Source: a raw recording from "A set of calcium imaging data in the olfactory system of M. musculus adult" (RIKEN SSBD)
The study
In vivo two-photon GCaMP imaging of the adult mouse olfactory system, from sensory neurons to mitral/tufted (M/T) cells, comparing activity during nasal airflow and during odors at several dilutions.

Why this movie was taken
It is one of many trials, apparently from an odor series; it was not selected for its content and may be uneventful. A living, tracheotomized mouse with GCaMP3 (brighter when calcium rises) in M/T cells, probably dendrites in glomeruli (inferred), gets artificial sniffing, one cycle per 0.6 s (inferred). Odor: "Hex" (hexanoic acid or hexanal) 1:100, read from the file label, for 12 s. Onset about 55 s, hence offset about 67 s, is inferred from signals in sampled trials, not recorded. Both panels show the same 453 x 24 µm strip, about 0.66 µm per displayed pixel. Top: fluorescence, fixed contrast, lightly smoothed. Bottom: dF/F against the 48-53 s mean, 4 µm blur: black no change; red, yellow, white increasing; blue, cyan decreasing. Frames are means of 3 scans, 0.103 s apart, covering 48.0-75.8 s of an 81 s recording. Without motion or bleaching correction, shifts can mimic signal changes; detector offset is not subtracted.

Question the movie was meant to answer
Does fluorescence in this strip change around the odor period or with the sniff cycle, and if so where, when and in which direction?

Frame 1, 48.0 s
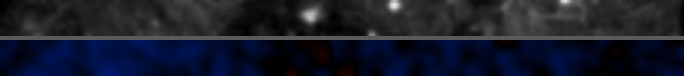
Mitral and tufted cells, the output neurons of the olfactory bulb, probably fill this strip with their apical dendritic tufts. In each glomerulus, sensory axons sharing one odorant receptor release glutamate onto these tufts; depolarization admits calcium, and GCaMP3 brightens. Local interneurons can suppress the same cells, so a glomerulus may be excited, inhibited or left alone by an odor. Nasal airflow alone can also drive sensory neurons, some of which are mechanosensitive, so the artificial sniff may pace M/T activity every 0.6 s without odor. The experiment tests how hexanoic acid or hexanal at 1:100 changes that baseline.

The odor is still about 7 s away, so the tissue should be seeing only pulsed air. Faint, textured GCaMP3 signal suggests neuropil at resting calcium, split by a darker gap that could be a border between glomeruli or a vessel. The few compact bright bodies, one inside the gap, may be tufted-cell somata or thick dendrites cut across; brightness alone does not show that they are firing. Most of the strip sits slightly below its 48–53 s mean, most evenly in the neuropil on the side of the gap away from the other bright bodies. That fits a low point in the sniff cycle, but slow drift or a small focus shift would look alike, and one frame cannot separate them.

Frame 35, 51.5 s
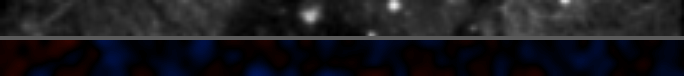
The mitral and tufted tufts are already being paced by the artificial sniff, before any odor. The neuropil across the gap from most of the bright bodies dips at 48.0, 48.6, 49.2, 49.8, 50.4 and 51.1 s and crests about 0.3 s after each dip, so GCaMP3 swings by roughly ±6% once every 0.60 s. The textured neuropil at the opposite end swings by about ±4% almost in step, and the neuropil beside the compact bodies by only 1–2%. The dark gap and the bodies barely follow.

Airflow-driven sensory input, raising dendritic calcium once per inhalation, is the likely cause. Nasal airflow is known to contribute to resting glomerular activity, and airflow sensitivity differs between glomeruli [PMC13116878], which fits the unequal swings. Sideways tissue movement at this rhythm stays below about 0.1 µm, too little to produce them. A small rhythmic focus change cannot be excluded from the baseline alone, and the sniff itself was not recorded.

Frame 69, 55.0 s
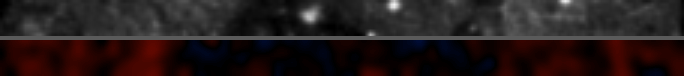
The mitral and tufted tufts keep following the airflow rhythm at resting calcium, and no odor response is present yet. From 51.5 to 55.0 s GCaMP3 continues to rise and fall every 0.6 s, by about ±5% across the gap and ±4–5% in the textured neuropil. The gap, the compact bodies and the neuropil beside them change by about 1% or less.

Both ends, hundreds of micrometres apart, crest within a few hundredths of a second of each other, as expected if one inhalation drives sensory neurons feeding several glomeruli at nearly the same delay. The stable size and timing suggest steady mechanosensory drive with little adaptation, although a focus change locked to the same rhythm would look similar.

The 55.0 s rise coincides with the inferred odor onset but is an ordinary crest of this cycle, so only an input larger than these crests would point to odor.

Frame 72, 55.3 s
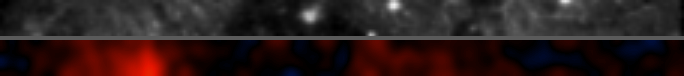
At least one group of mitral and tufted tufts now appears to be excited selectively, the first plausible odor response. GCaMP3 in the neuropil across the gap from most bright bodies jumps to about 14% at 55.3 s, more than in any earlier rise. The brightening spans roughly 70 µm, about the size of one glomerulus, and peaks inside the neuropil rather than at its border. Neuropil beside the other bright bodies rises weakly, while the opposite end stays near or slightly below baseline.

That unevenness fits odor-activated sensory axons releasing glutamate into particular glomeruli, and the timing matches the inferred onset. A local tissue shift remains possible in a single frame, so persistence or recurrence on later sniffs is the test.

The fall at both ends by 55.1–55.2 s is the usual trough of the 0.6 s airflow cycle. The new input therefore starts on the rising phase of a sniff, as expected if odor arrives with the inhaled air.

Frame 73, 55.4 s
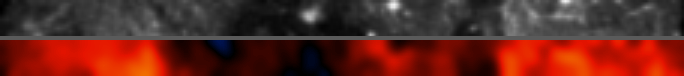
The mitral and tufted tufts at both ends of the strip are now strongly excited, consistent with a synchronous burst of sensory input on one inhalation. Across the gap, GCaMP3 stays high for a second frame, strengthens and spreads outward to roughly 110 µm. The opposite end climbs from near baseline to a similar level in about 0.1 s, and its textured neuropil visibly brightens up to a sharp border, as expected if a separate glomerulus or two were recruited. Neuropil between them rises only patchily.

The earlier impression of selective excitation was premature: the far end was later, not unresponsive. Such a lag probably reflects receptors with different odor sensitivity, since in other recordings glomeruli differ in latency within a sniff.

The compact bodies hold position and, like the gap, barely change, which makes movement less likely. Odor is the best explanation given the inferred onset, but an unusually strong airflow response still needs excluding by what follows on later sniffs.

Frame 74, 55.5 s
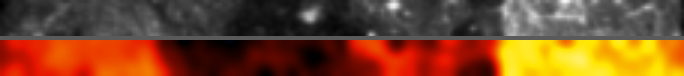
The mitral and tufted tufts at the end with the bright, textured neuropil are now the most strongly excited, having started later than those across the gap. In about 0.1 s their GCaMP3 signal rises far above the other end's over some 120 µm, and fine processes, probably dendritic branches, stand out in the fluorescence itself. The rise stops abruptly at the neuropil border, as expected if sensory input is confined to one or two glomeruli; scattered light or a general focus change should not respect that edge.

Across the gap, calcium is still climbing but more slowly, from about 34% to 43% in the core, and the outer edge of the strip fills in from 18% to 33%. Neuropil beside the compact bodies gains modestly, and the gap and bodies remain nearly flat.

The lag I linked to odor sensitivity now needs caution: more sensitive glomeruli often respond earlier, yet here the later one is stronger. Differences in receptor kinetics, local inhibition or GCaMP3 level could contribute.

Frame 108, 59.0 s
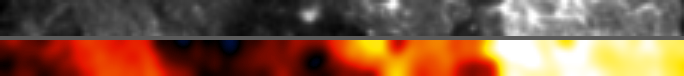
The mitral and tufted tufts hold a response that is renewed by every sniff, as expected if each inhalation delivers odor to their glomeruli; a single strong airflow response is excluded. Across the gap, GCaMP3 in the core crests near 40–47% and falls back to about 12–20% every 0.6 s, roughly twice the swing seen in plain air, while its cycle mean eases from about 35% to 26%. The outer margin has an extra transient on the first odor sniff only, then cycles around a lasting excess of some 12%.

Neuropil beside the compact bodies builds in steps, to about 23% on the first odor sniff and 46% on the second, then cycles around 45–50% with crests slightly behind the core's. That build-up suggests calcium summing between sniffs.

In the textured neuropil the signal exceeds the dF/F scale from about 55.8 s, hiding its peak and any modulation. By 59.0 s it eases, most clearly in the outer half, where sniff-rate swings begin to show. Sensory adaptation or interneuron inhibition could explain these declines.

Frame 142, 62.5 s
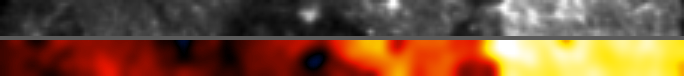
The mitral and tufted tufts are easing at different rates while still responding to each sniff, with the odor presumably present. Across the gap, the core keeps cycling every 0.6 s between troughs near 10% and crests that shrink from about 38% to 32%, so its mean slips from roughly 24% to 20%. Neuropil beside the compact bodies cycles between about 39% and 60% without a lasting loss.

The textured neuropil falls from about 146% to 118% up to its sharp border, and as it leaves the top of the scale its own sniff cycle emerges. It crests some 0.25 s after the core, although the two were nearly in step in plain air. A fixed tissue movement should not change its timing between regions, so glomerulus-specific delay of input, or inhibition on each sniff, is more likely. Sensory adaptation probably underlies the slow decline.

The isolated body in the gap shows a persistent decrease toward one edge and an increase on the opposite side. A tissue shift of about 0.7 µm explains that pairing better than inhibition of this cell.

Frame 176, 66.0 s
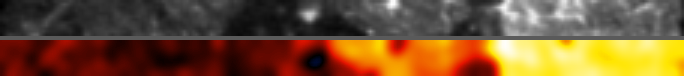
The mitral and tufted tufts in all the responding regions are still being driven on every sniff, and none has stopped responding. Across the gap, the core falls to about 9% between sniffs, as at 63.6 s, but crests near 30% each time. The range barely changes through 66.0 s, with a cycle mean near 18%, so renewed odor input is probably balanced against adaptation or inhibition. Neuropil beside the compact bodies swings between about 38% and 61%, and its mean creeps upward late in the interval.

The textured neuropil falls on average from about 118% to near 92%, while its sniff cycle deepens to swings of some 30–35 percentage points. It crests almost 0.3 s after the core, close to exact alternation. A deeper trough as the mean falls suggests that drive between sniffs is being lost faster than the peak response, as adaptation or recurrent inhibition could produce. Opposite timing in two strongly modulated glomeruli fits different latencies within the sniff better than a shared focus change.

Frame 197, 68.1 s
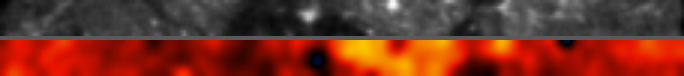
The mitral and tufted tufts in the textured neuropil lose their strong drive after one last full response, consistent with odor leaving near the inferred 67 s offset. Their GCaMP3 still crests near 106% at 66.6 and 67.2 s, with troughs near 70%. The next crest, at 67.7 s, reaches only about 62%, and the signal is near 21% by 68.1 s, lingering most at the sharp border. Reduced receptor input on each successive sniff, followed by calcium clearance and indicator decay, would explain these steps.

The tufts beside the compact bodies stay near 50%, so a shared focus change or bleaching fits poorly. Across the gap, the core continues its 0.6 s cycle, cresting at 20–29%.

Neuropil between that core and the gap, weakly affected during the odor, instead brightens at 67.4 s, from about 7% to 15%, and holds. Such a rise at odor removal could be release from inhibition or an offset response. Repeat trials show it too, though a small tissue shift or a few newly visible bright structures could contribute.

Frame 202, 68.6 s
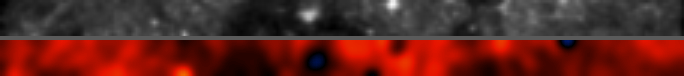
The mitral and tufted tufts beside the compact bodies now lose most of their drive too, extending the apparent response to odor removal. Their GCaMP3 excess falls from about 49% at 68.1 s to 31% by 68.4 s, then more slowly to 24% by 68.6 s. They trail the textured neuropil's collapse by about half a second, so a slightly later last burst of input plus calcium clearance and indicator decay could explain the delay; prolonged detection of residual odor is not required.

Across the gap, the weak excess falls at 68.3–68.4 s and returns broadly by 68.6 s, the next cycle of the 0.6 s sniff rhythm, driven by airflow or residual odor. The textured neuropil moves oppositely, rising at 68.3–68.4 s and then fading, so it keeps the shifted timing it had during odor. The rise in the neuropil nearest the gap is already subsiding.

A fixed tilt would be expected to preserve the nearly matched timing seen in plain air, which makes glomerulus-specific timing the better explanation.

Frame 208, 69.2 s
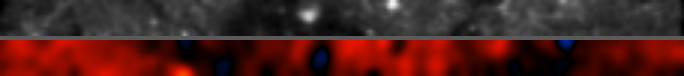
The mitral and tufted tufts at the two ends of the strip go on alternating with the 0.6 s sniff after the odor has gone. Across the gap, GCaMP3 falls after 68.6 s to a trough at 69.0 s and is back by 69.1–69.2 s. The textured neuropil does the opposite, rising at 68.9–69.0 s and fading by 69.2 s, as it did one cycle earlier.

Airflow or residual odor probably drives these glomeruli at different sniff phases, since glomeruli differ in latency. A fall within 0.2–0.3 s is compatible with GCaMP3, whose fluorescence decays over about 0.2 s in beating heart cells [PMC4630588], and sideways movement at this rhythm is below about 0.1 µm. The exact 0.6 s period suits the artificial sniffer better than the mouse's own breathing, which should vary.

The tufts beside the compact bodies do not clearly follow either end: their excess declines from about 25% to 18%, probably a residual of their odor response.

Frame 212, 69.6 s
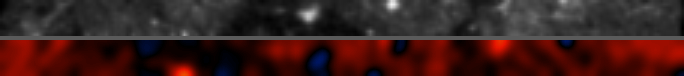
The mitral and tufted tufts at both ends stay locked to the 0.6 s sniff while their average calcium keeps falling. Across the gap, GCaMP3 falls from 69.2–69.3 s and almost reaches baseline in the core at 69.5–69.6 s, while the outer margin keeps some 13–15% excess. The textured neuropil dips slightly below its pre-odor mean near the sharp border at 69.3–69.4 s, then rises along its length by 69.5 s.

Because that dip reverses within about 0.1 s, lasting post-odor inhibition is not yet shown; it is the trough of a cycle riding on a decaying odor response. The two ends crest at different sniff phases, as they already did during the odor, which fits glomeruli receiving airflow-driven input at different delays better than rhythmic tilting.

The tufts beside the compact bodies hold their excess until 69.3 s, then weaken to about 9–12% by 69.5–69.6 s, probably through loss of residual odor drive.

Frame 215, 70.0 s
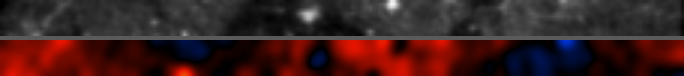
The mitral and tufted tufts at the two ends complete another sniff cycle, with the usual opposite timing. Across the gap, GCaMP3 rebounds at 69.7–69.9 s and eases by 70.0 s, most strongly in the outer half; the neuropil nearest the gap stays near or below baseline. The textured neuropil falls over the same frames, and roughly 60 µm of it inside the sharp border is below its pre-odor mean by 69.9–70.0 s, deeper and wider than the dip one cycle earlier. Probably the residual odor response is still decaying beneath the rhythm, although post-odor inhibition or reduced sensory drive could deepen the trough.

The tufts beside the compact bodies rise from about 11% to 16% at 70.0 s, so their weakening at 69.5–69.6 s was not simply loss of residual drive. Sniff-rate modulation is nearly lost in these tufts after the odor, so this looks like an irregular event, perhaps spontaneous activity or a late airflow response.

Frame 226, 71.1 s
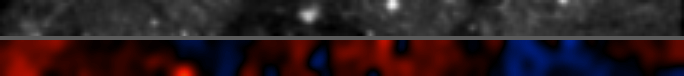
The mitral and tufted tufts across the gap keep cycling with the sniff, but those in the textured neuropil are settling below their pre-odor level. Across the gap, GCaMP3 at the outer margin falls nearly to baseline by 70.2 s, crests at 70.5 s, falls again by 70.9 s and rebounds at 71.1 s, and the core follows at a lower level, touching baseline in its troughs.

The textured neuropil rebounds at 70.2 s, then stays low beside its sharp border from 70.4 s, barely lifting at 70.7 s and spreading to some 85 µm by 71.1 s. My dismissal of a lasting post-odor decrease was therefore premature. Interneuron inhibition, post-excitatory hyperpolarization, or adapted sensory neurons that no longer respond fully to airflow could contribute, as could slow focus drift. The airflow swing there is also shrinking, which favors reduced sensory drive.

The tufts beside the compact bodies ease gradually after 70.2 s without following either end, probably losing residual drive.

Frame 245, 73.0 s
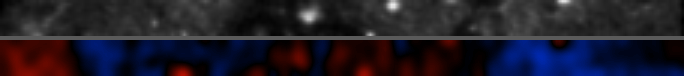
The mitral and tufted tufts in the textured neuropil sink further below their pre-odor level and respond less and less to each sniff. Their GCaMP3 partly recovers at 71.4 and 72.0 s but barely at 72.7 s, and by 73.0 s the deficit spans about 130 µm, nearly to the strip's outer end. Across the gap, the outer margin still swings by almost ±6%, peaking at 71.1, 71.7, 72.4 and 73.0 s, as the core increasingly stays below baseline.

A deficit plus a weakened airflow swing fits sensory neurons adapted by the odor: the pre-odor mean already contained airflow-driven calcium. In other mice, habituation after 30 s of odor was traced mainly to the sensory periphery [PMC4585128]. Lingering interneuron inhibition or post-excitatory hyperpolarization could add to it. The isolated body's paired loss and gain reveals a tissue shift under 1 µm, but a sideways shift that small predicts far less change; a focus change remains possible. Stable gap signal argues against uniform bleaching.

The excess beside the compact bodies grows at 71.4–71.7 s, then fades to weak patches by 73.0 s, without following the sniff.

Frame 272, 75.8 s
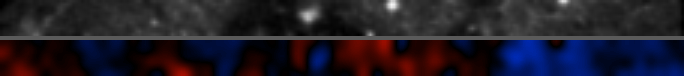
The mitral and tufted tufts in the textured neuropil level off below their pre-odor state and have almost stopped following the sniff. GCaMP3 inside the sharp border settles about 11–12% low by 74.8–75.8 s, and its 0.6 s swing is down to about ±1%, from about ±4% before odor. Weakened airflow drive after sensory adaptation, interneuron inhibition or hyperpolarization could sustain a deficit more than 8 s after the inferred odor offset; slow focus drift could contribute.

Across the gap, the outer margin continues at nearly its pre-odor swing of ±6% around a small excess, so the sniff itself has not stopped. The adjoining core, which the odor excited more, sits about 6% low and swings by ±4%. The glomeruli that responded more to odor are thus the ones with reduced resting signal and airflow response, though one trial cannot prove the link.

The tufts beside the compact bodies regain a little calcium signal around 74.2–74.5 s and again near 75.4 s, then weaken. These irregular rises do not fit simple decay of odor drive; spontaneous activity or movement may contribute.

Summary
Odor-activated sensory axons release glutamate onto mitral and tufted (M/T) tufts in glomeruli. Calcium then rises and GCaMP3 brightens, while adaptation and local interneurons can limit the response. From 48.0 to 55.0 s the tufts at both ends followed a 0.60 s rhythm nearly in step, by ±4–6%, probably airflow-driven. Neuropil across the gap brightened at 55.3 s. By 55.4–55.5 s the textured neuropil at the opposite end overtook it up to a sharp border, and the neuropil beside the compact bodies built up over the first two odor sniffs. All three then responded on every sniff. The group across the gap cycled between about 10% and 30–45%, easing but never stopping. The textured neuropil exceeded the scale, then declined to about 90% with sniff swings of some 30 points. It collapsed at 67.4–68.1 s, and its neighbor at 68.1–68.6 s, while neuropil nearest the gap rose briefly at 67.4–68.1 s. By 75.8 s the textured neuropil was about 12% below its pre-odor level and barely followed the sniff.

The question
Yes to both parts. Around the odor period, fluorescence rises regionally from 55.3–55.5 s and falls at 67.4–68.6 s; the gap and compact bodies change little. Three repeat trials show the same pattern, although onset and offset were inferred from signals, so they are not independent proof. Fluorescence also follows a 0.60 s cycle throughout. The swing is about ±6% across the gap and ±4% in the textured neuropil before odor, roughly ±12% in the core across the gap during odor, and up to ±18% in the textured neuropil late in the odor. The ends are nearly in step before odor and close to opposite during and after it. Sideways movement is far too small to cause this, and the change in relative timing argues against a fixed focus wobble, but sniff timing was not recorded.

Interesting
1. Odor changed when in the sniff each glomerulus was active: the textured neuropil went from nearly in step with the other end to cresting about 0.25–0.3 s later. Different receptor latencies or inhibition on each sniff could do this. Confidence is high for the shift, which recurs in repeat trials, and low for its cause. Recording sniff pressure, imaging sensory axon terminals alongside M/T tufts and blocking GABA receptors would test it.

2. Odor removal was read differently by neighboring regions. The tufts beside the compact bodies shut off about half a second after the textured neuropil, a delay of 0.1–0.6 s in repeats, while neuropil nearest the gap rose in all four trials. Residual odor could prolong the first and release from inhibition could cause the second; both are guesses. Recording odor concentration and shifting offset relative to the sniff would separate these.

3. The most strongly driven tufts later fell below baseline and lost most of their airflow response. Across the four trials in file order the deficit was about 0, 2, 8 and 11%. Sensory adaptation is a plausible cause, since habituation after longer odor exposure is mainly peripheral in other mice [PMC4585128]; inhibition or focus drift could contribute. Confidence is moderate for the change and low for its cause. Motion-corrected blank trials, a calcium-insensitive reference and longer intervals between odors would test it.

